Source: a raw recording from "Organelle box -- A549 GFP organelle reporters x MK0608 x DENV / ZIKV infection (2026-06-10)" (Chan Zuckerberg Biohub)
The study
Live A549 human lung adenocarcinoma cells carrying one GFP organelle marker and one mCherry virus reporter were filmed with or without dengue or Zika virus, in the antiviral MK-0608 or its solvent DMSO. Other movies with this marker show uninfected cells in MK-0608 (30 uM) and Zika-infected cells in DMSO or MK-0608.

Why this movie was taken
It is one of 9 fields of the uninfected, DMSO (vehicle) condition, well 012, a control without virus or antiviral. Top left: GFP-SEC61B (endoplasmic reticulum marker), a maximum projection that may not span the cells' whole depth. Top right: label-free phase, one plane. Bottom left: mCherry pAL17, a Zika translocation sensor; from general knowledge, such sensors are anchored in the endoplasmic reticulum and move into the nucleus when cut by the viral protease. Bottom right: merge, GFP green, mCherry magenta. Spinning-disk confocal, 0.352 µm per pixel, 4 frames at 0, 6, 12 and 18 h after the first frame. Cells can move, divide or detach unseen between frames. Contrast is fixed, gamma 0.7; the brightest parts can saturate. Bleaching, drift and focus are uncorrected. Fields may overlap and are not independent replicates.

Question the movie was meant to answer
Without virus or antiviral, do the cells, the SEC61B signal and the sensor's location change over 18 h, and if so how?

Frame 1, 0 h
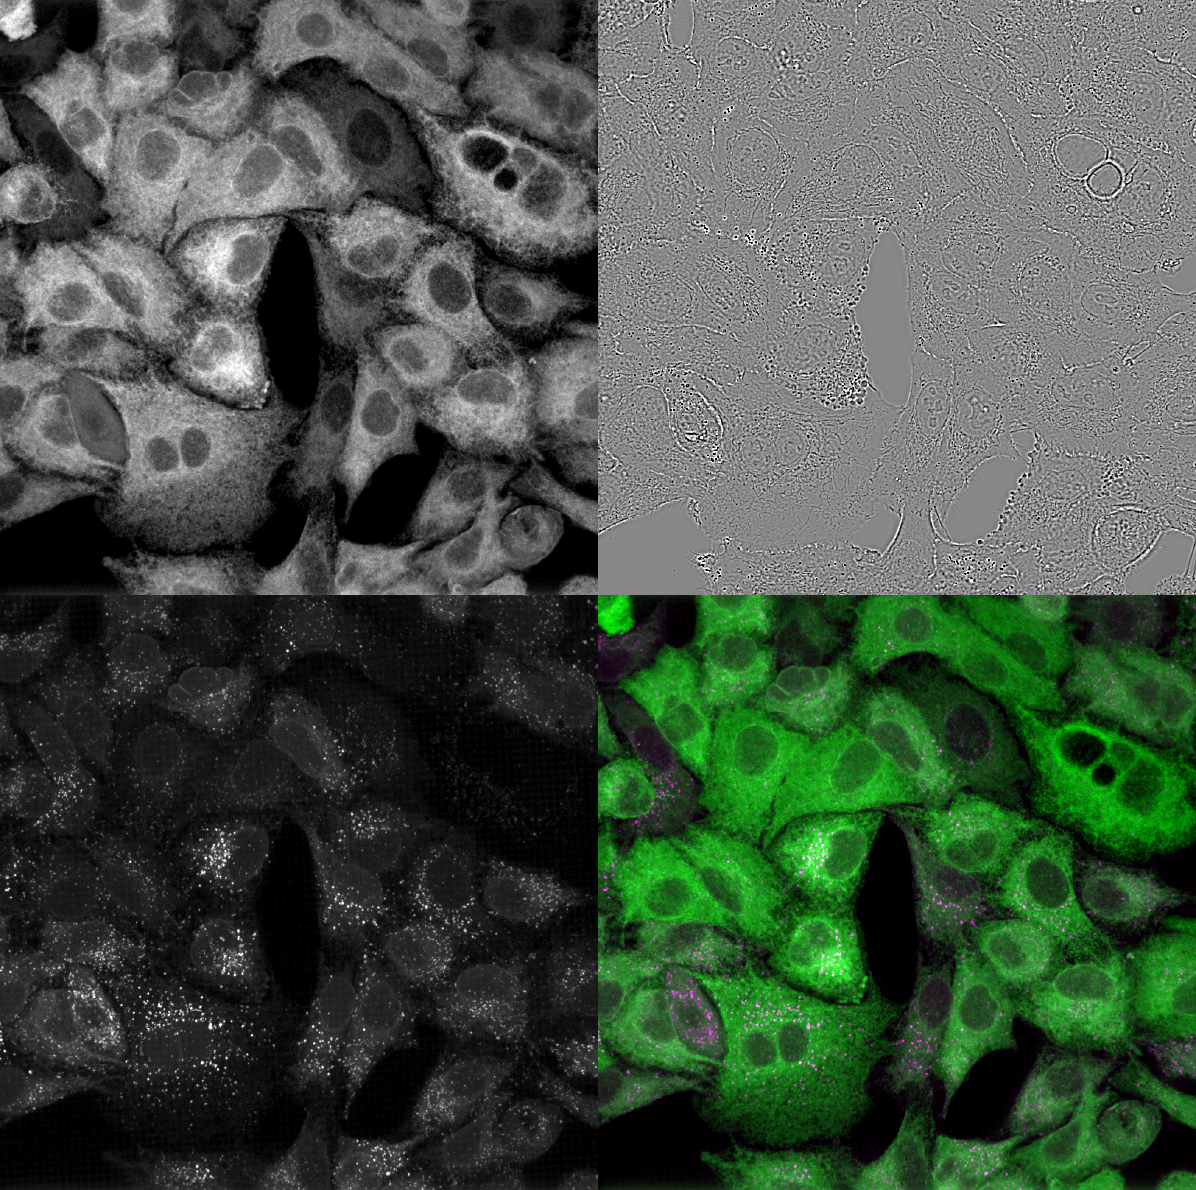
These A549 cells are lung adenocarcinoma epithelial cells that spread into a nearly continuous sheet, each with an endoplasmic reticulum (ER) running from the nuclear envelope to the cell edge. SEC61B, a subunit of the ER's protein-import channel, marks that network. Zika replicates on ER membranes, and its protease should cut the pAL17 sensor free to enter the nucleus, as it does with comparable ER-anchored reporters of flavivirus protease (PMC12336820). With neither virus nor drug, this field asks how much ER and sensor change on their own over 18 h.

At the start gaps take up about a tenth of the field. Most cells look well spread and intact: SEC61B forms a fine mesh, dense around the nucleus and thinner outward, with rimmed, darker nuclei. Its level differs widely between neighbours, probably through unequal expression and cell thickness. The culture is already heterogeneous without infection: one large cell has two nuclei, another a nucleus split into lobes, a third holds big round vacuoles that exclude SEC61B, and two SEC61B-bright cells beside a gap are rich in granules in phase. A rounded cell near the lower edge, with concentric ER around a dark, irregular centre, is probably in mitosis.

The sensor is not concentrated in nuclei. It appears mainly as cytoplasmic puncta, often clustered beside the nucleus, over a weak haze that outlines some nuclear rims, as an ER-anchored pool could. The haze also covers nuclei, typically a little more weakly than the cytoplasm around them. The puncta do not trace the ER mesh; they may be lysosomes, where mCherry can keep glowing (PMC3931630), or aggregates. The vacuolated cell carries almost no sensor, so it would report little. Later nuclear signal must be judged against this baseline.

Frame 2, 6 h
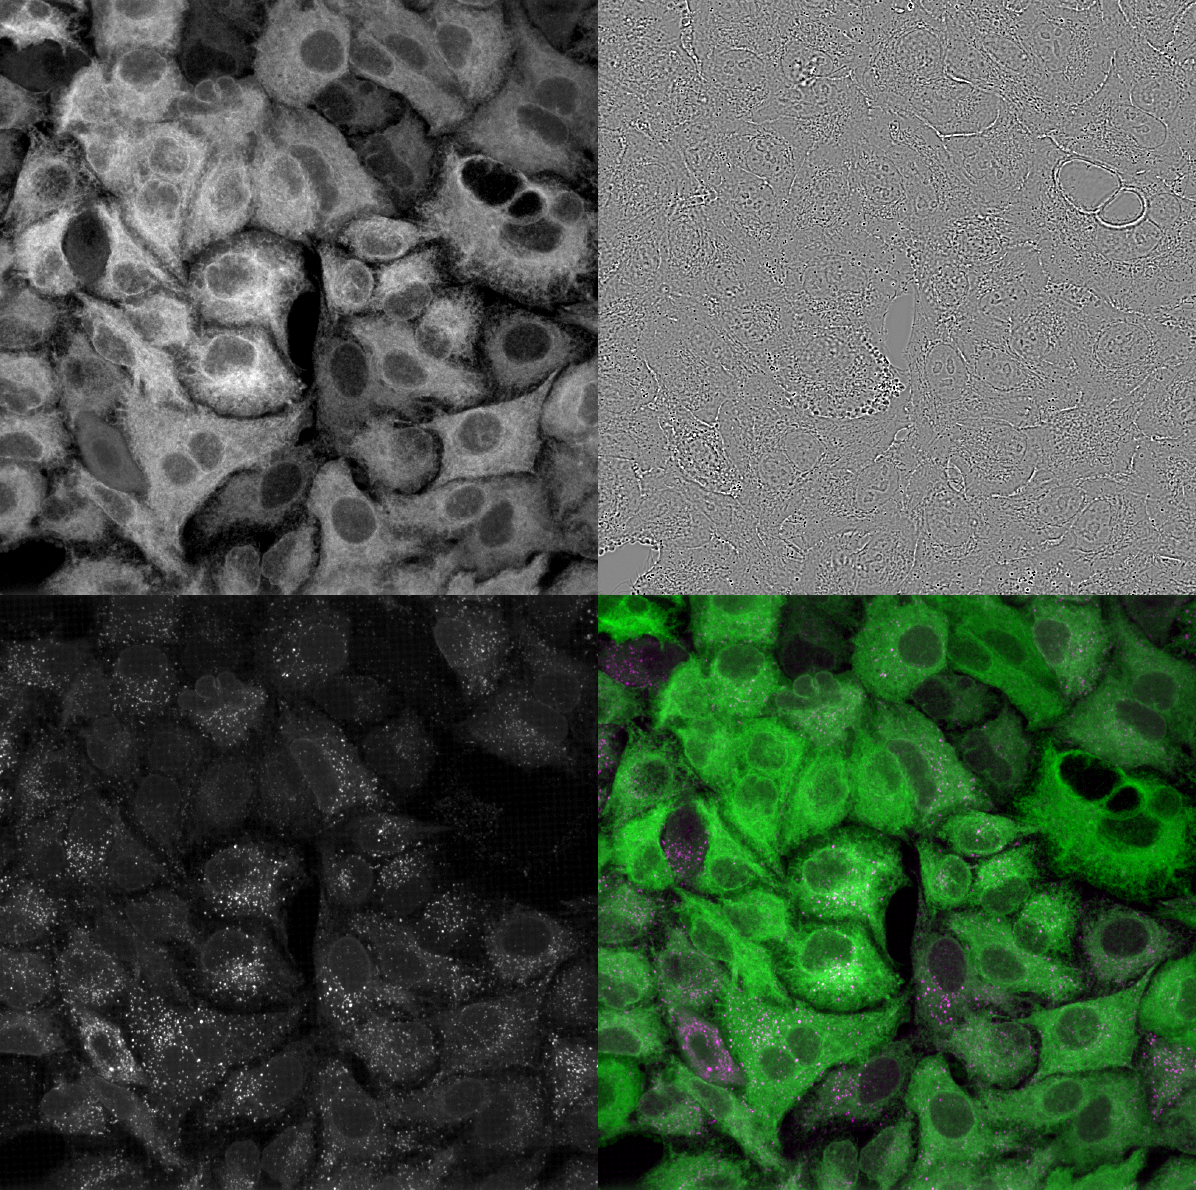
The sheet is filling its remaining gaps, as healthy epithelial cells do when they spread, migrate and proliferate. Cell-free area has fallen from about 10% to 2% of the field: the central gap has narrowed to a slit, and the openings below and beside the binucleate cell are largely covered. Division probably contributes. Above the central gap, one large SEC61B-poor cell has been replaced by two smaller SEC61B-poor cells, as expected if daughters inherit the mother's low expression, although division itself fell between frames. Other small neighbouring cells could be daughters or arrivals. The rounded, probably mitotic cell near the lower edge is gone as such, with flat cells there instead. The binucleate cell has become more angular as neighbours occupy the space around it.

SEC61B still forms a mesh with nuclear rims and varies widely between cells. The two bright cells beside the gap survive and have spread, so their strong ER signal and granules did not mean imminent death. The vacuolated cell also persists, and both its vacuoles have roughly doubled in cross-section, the larger from about 11 to 16 µm across, probably by fluid uptake or membrane fusion.

The sensor stays in cytoplasmic puncta, with no new nuclear accumulation; even the compact, sensor-bright cell beside the binucleate one has a darker nucleus. That fits the absence of viral protease, and shows that crowding and reshaping alone do not move the sensor.

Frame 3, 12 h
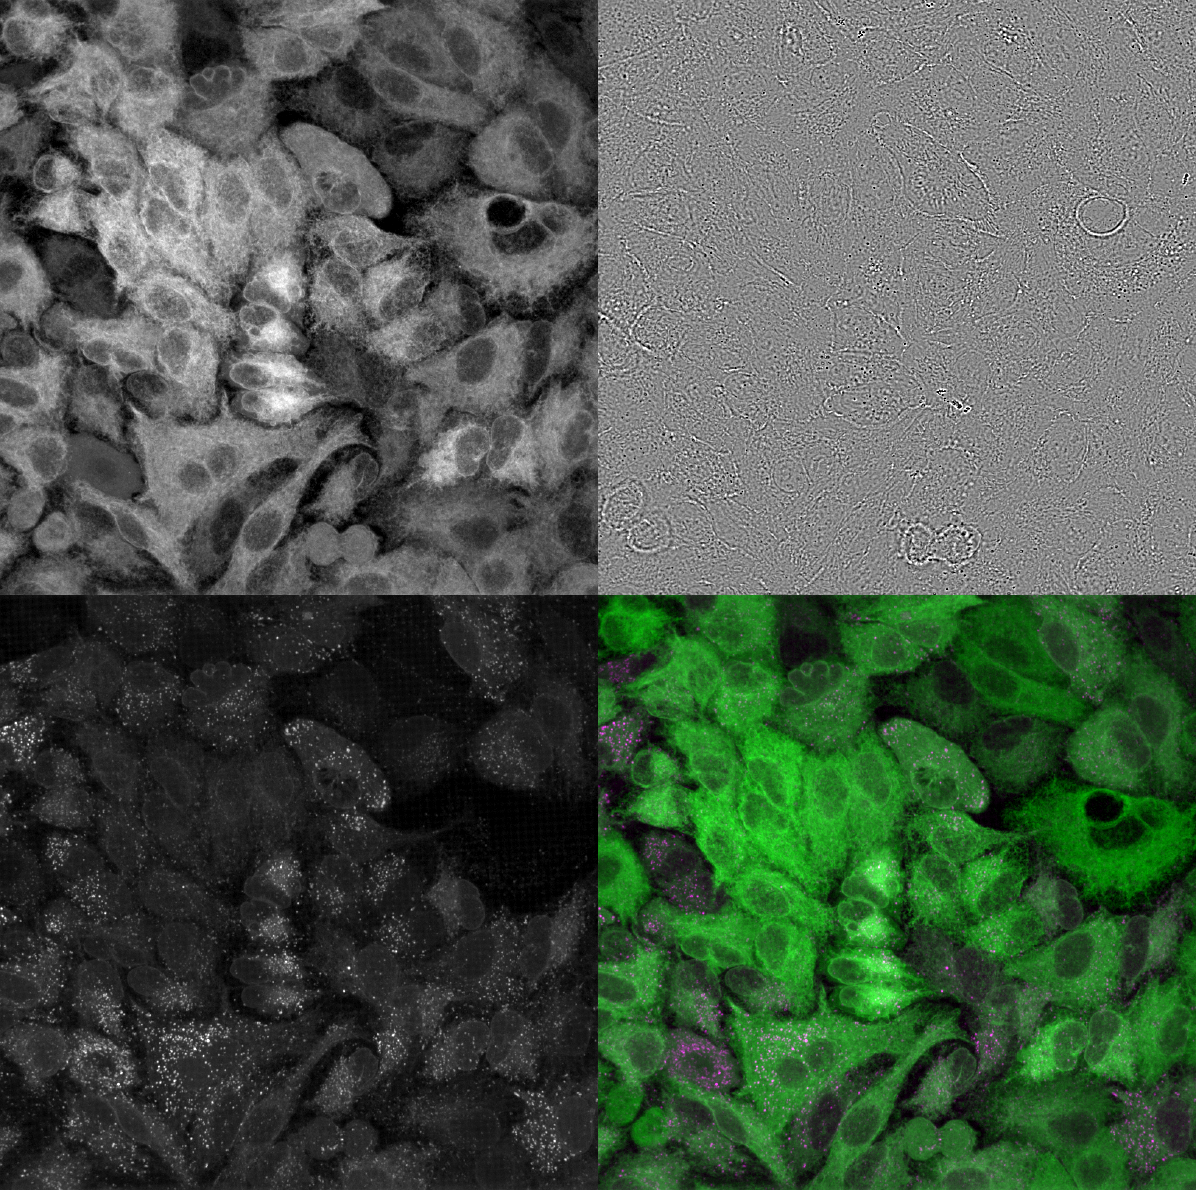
The sheet is proliferating: the two SEC61B-bright, granule-rich cells beside the central gap have apparently each divided. Four small cells now stand in their place, sharing the strong ER signal and clustered sensor puncta, as expected if daughters inherit both from the mother, although division itself fell between frames. A rounded pair joined at a narrow waist near the lower edge is probably in cytokinesis, the most direct sign of division so far. Two more rounded cells lie side by side below the compact sensor-bright cell, probably mitotic or newly divided. New cells and migrating neighbours have closed the central gap, leaving under 1% of the field uncovered.

Above the former gap, a sensor-rich cell has lost its ER mesh for a smooth SEC61B signal with a sharp outline. Dark lumps in its partly rimmed nuclear region exclude both SEC61B and the sensor, and its puncta crowd toward the cell's ends. It may be entering or leaving mitosis with condensed chromosomes, though a stressed cell with a broken-up nucleus could look similar.

The binucleate cell remains undivided. The vacuolated cell now has one large vacuole, about 11 µm across, instead of two and keeps its ER mesh, so the earlier swelling was not a steady march to death; the vacuoles may have fused, emptied or shrunk.

SEC61B brightness varies with cell shape and lineage, and the mesh and nuclear rims persist in most cells. The sensor remains punctate and cytoplasmic with no clear nuclear accumulation, so apparent divisions have not left it in daughter nuclei.

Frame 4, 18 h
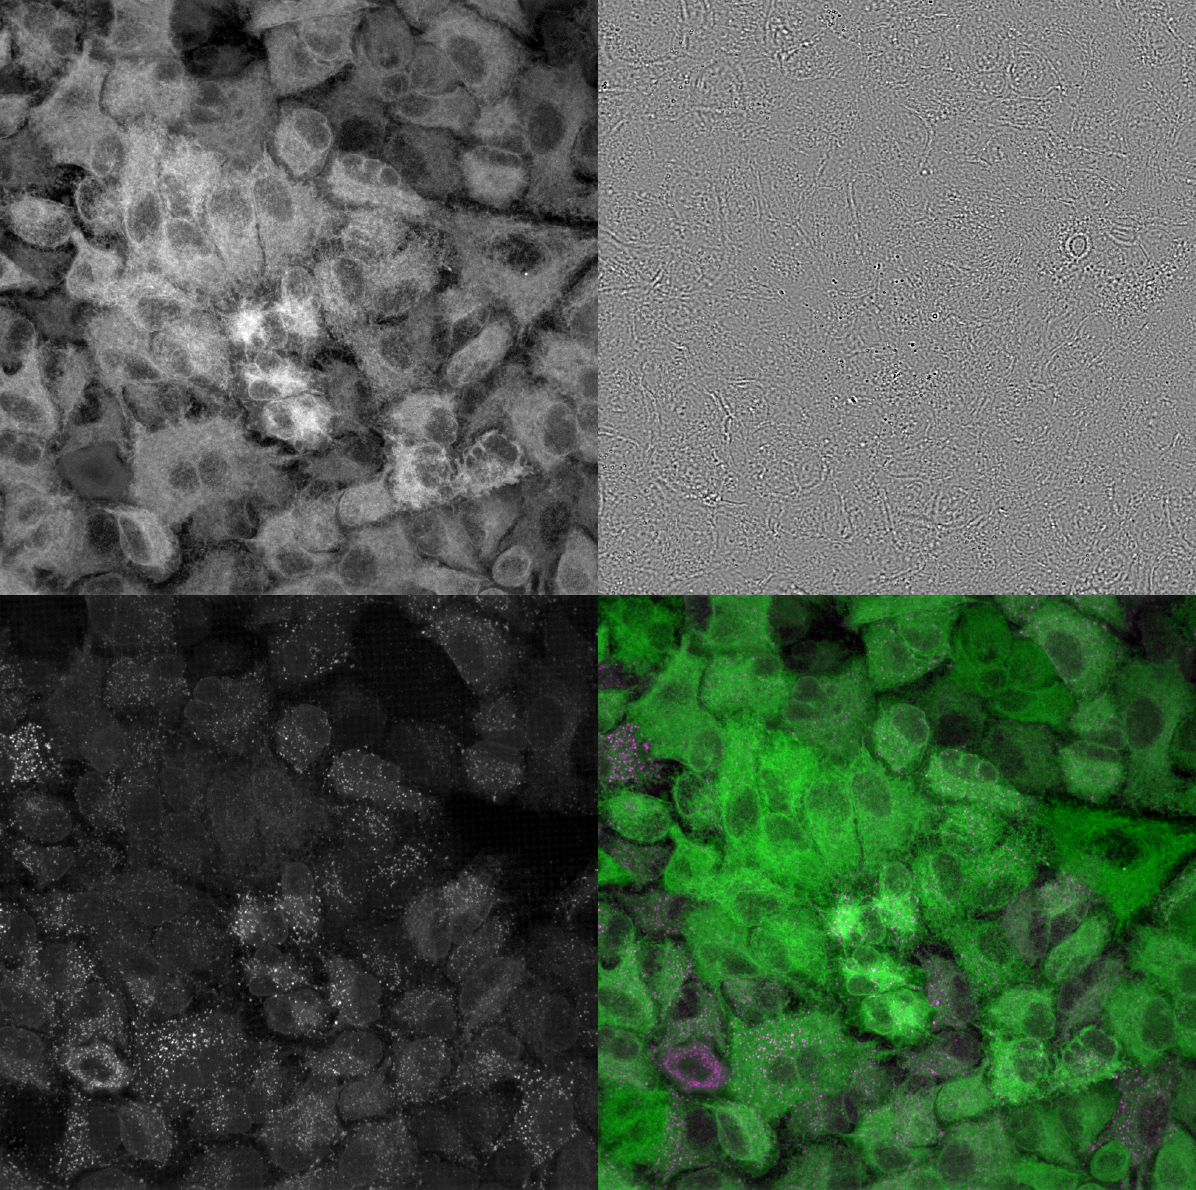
The uninfected sheet keeps tightening without a sign of widespread damage; almost no bare space is left, and the field holds about 76 countable nuclei against about 46 at the start, through division, arrivals or both. The rounded pair near the lower edge is gone as such, and flattened cells with rimmed nuclei occupy its place; they are probably its daughters, respread after cytokinesis, though arriving neighbours could look the same. The two rounded cells below the compact cell are also gone as such. The four SEC61B-bright cells remain clustered but have shifted against one another, so the strong ER signal persists in that presumed lineage.

Where the smooth, possibly mitotic cell lay there are now two sensor-rich cells with ER mesh, one with a row of small rimmed nuclear compartments. They may be its daughters after faulty chromosome segregation, but the step between was not seen. Lobing is not always new: a cell near the top has kept its lobed nucleus since 0 h, so such a nucleus can be stable.

The vacuolated cell no longer shows a large SEC61B-free void. A small ring in phase may be the vacuole's remnant, after loss of fluid or membrane, though phase is less sharp here. The binucleate cell still has two nuclei.

SEC61B keeps its mesh and nuclear rims. The sensor stays punctate, and the compact sensor-bright cell keeps its ring around a dark nucleus at nearly the brightness it had at 0 h. Over 18 h, then, growth and crowding rearrange cells and ER without clear nuclear translocation.

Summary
A549 cells in this uninfected, vehicle-treated culture act as a growing epithelium. ER membranes marked by SEC61B are continuous with the nuclear envelope and reshape as cells spread, crowd and divide. With no viral protease present, the sensor should stay out of nuclei.

At 0 h gaps took up about 10% of the field, SEC61B varied widely between cells, sensor puncta lay in the cytoplasm, and one rounded cell was probably in mitosis. By 6 h only about 2% was bare, and a SEC61B-poor cell had apparently become two. By 12 h the central gap was closed, four small SEC61B-bright cells stood where two had been, one rounded pair was probably in cytokinesis, and two other rounded cells lay side by side. By 18 h these rounded cells were gone as such, probably respread, and countable nuclei had risen from about 46 to about 76, through division, arrivals or both. One cell's vacuoles swelled by 6 h; one large vacuole remained at 12 h and at most a small remnant at 18 h. The binucleate cell stayed undivided. No widespread damage or loss of cells appeared.

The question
The cells change, but the sensor's basic location does not. Gaps close and crowding rises from each frame to the next, with apparent divisions by 6 and 12 h. SEC61B keeps its mesh and nuclear rims in most cells, and its average level over cell-covered area stays within about 5%; the mesh looks less crisp late, at least partly from focus and crowding. The sensor remains mainly punctate and cytoplasmic. Its puncta-free haze in sampled nuclei was typically 0.84 to 0.90 of that in nearby cytoplasm at all four times. In a Zika-infected DMSO field of the same dataset, ten clearly positive nuclei at 18 h had about 4 to 10 times the cytoplasmic haze, so the sensor can report here and did not.

The answer is clear for the absence of obvious translocation in this field, but partial overall. The number of puncta barely changed while their summed brightness fell by about 13% and the haze rose; bleaching, focus, dilution and crowding cannot be separated. Some cells carry almost no sensor, and brief events between frames would be missed.

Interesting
1. The compact, sensor-bright cell has smooth SEC61B-channel signal with little mesh, and a sensor ring around its dark nucleus from 0 to 18 h, with little change in brightness. It may contain free GFP, or have stressed or compacted ER. The pattern is clear and lasting, the cause uncertain. Staining endogenous ER proteins and a viability dye would help.

2. The binucleate cell stays undivided for 18 h while neighbours apparently divide. Forced cytokinesis failure stabilises p53 and arrests A549 cells (PMC5287111), although a general tetraploidy checkpoint is disputed (PMC554097); it may also simply cycle slowly. Confidence is low with one cell; a FUCCI cell-cycle reporter, p21 staining and longer filming would test it.

3. Some cells show lobed or clustered nuclear compartments. One keeps them from 0 to 18 h; another appears at 18 h where a smooth, possibly mitotic cell lay at 12 h. These could follow faulty chromosome segregation or be deformed nuclei. Confidence is moderate for the shapes, low for the cause. A live DNA label with frames every few minutes, plus lamin staining, would distinguish them.

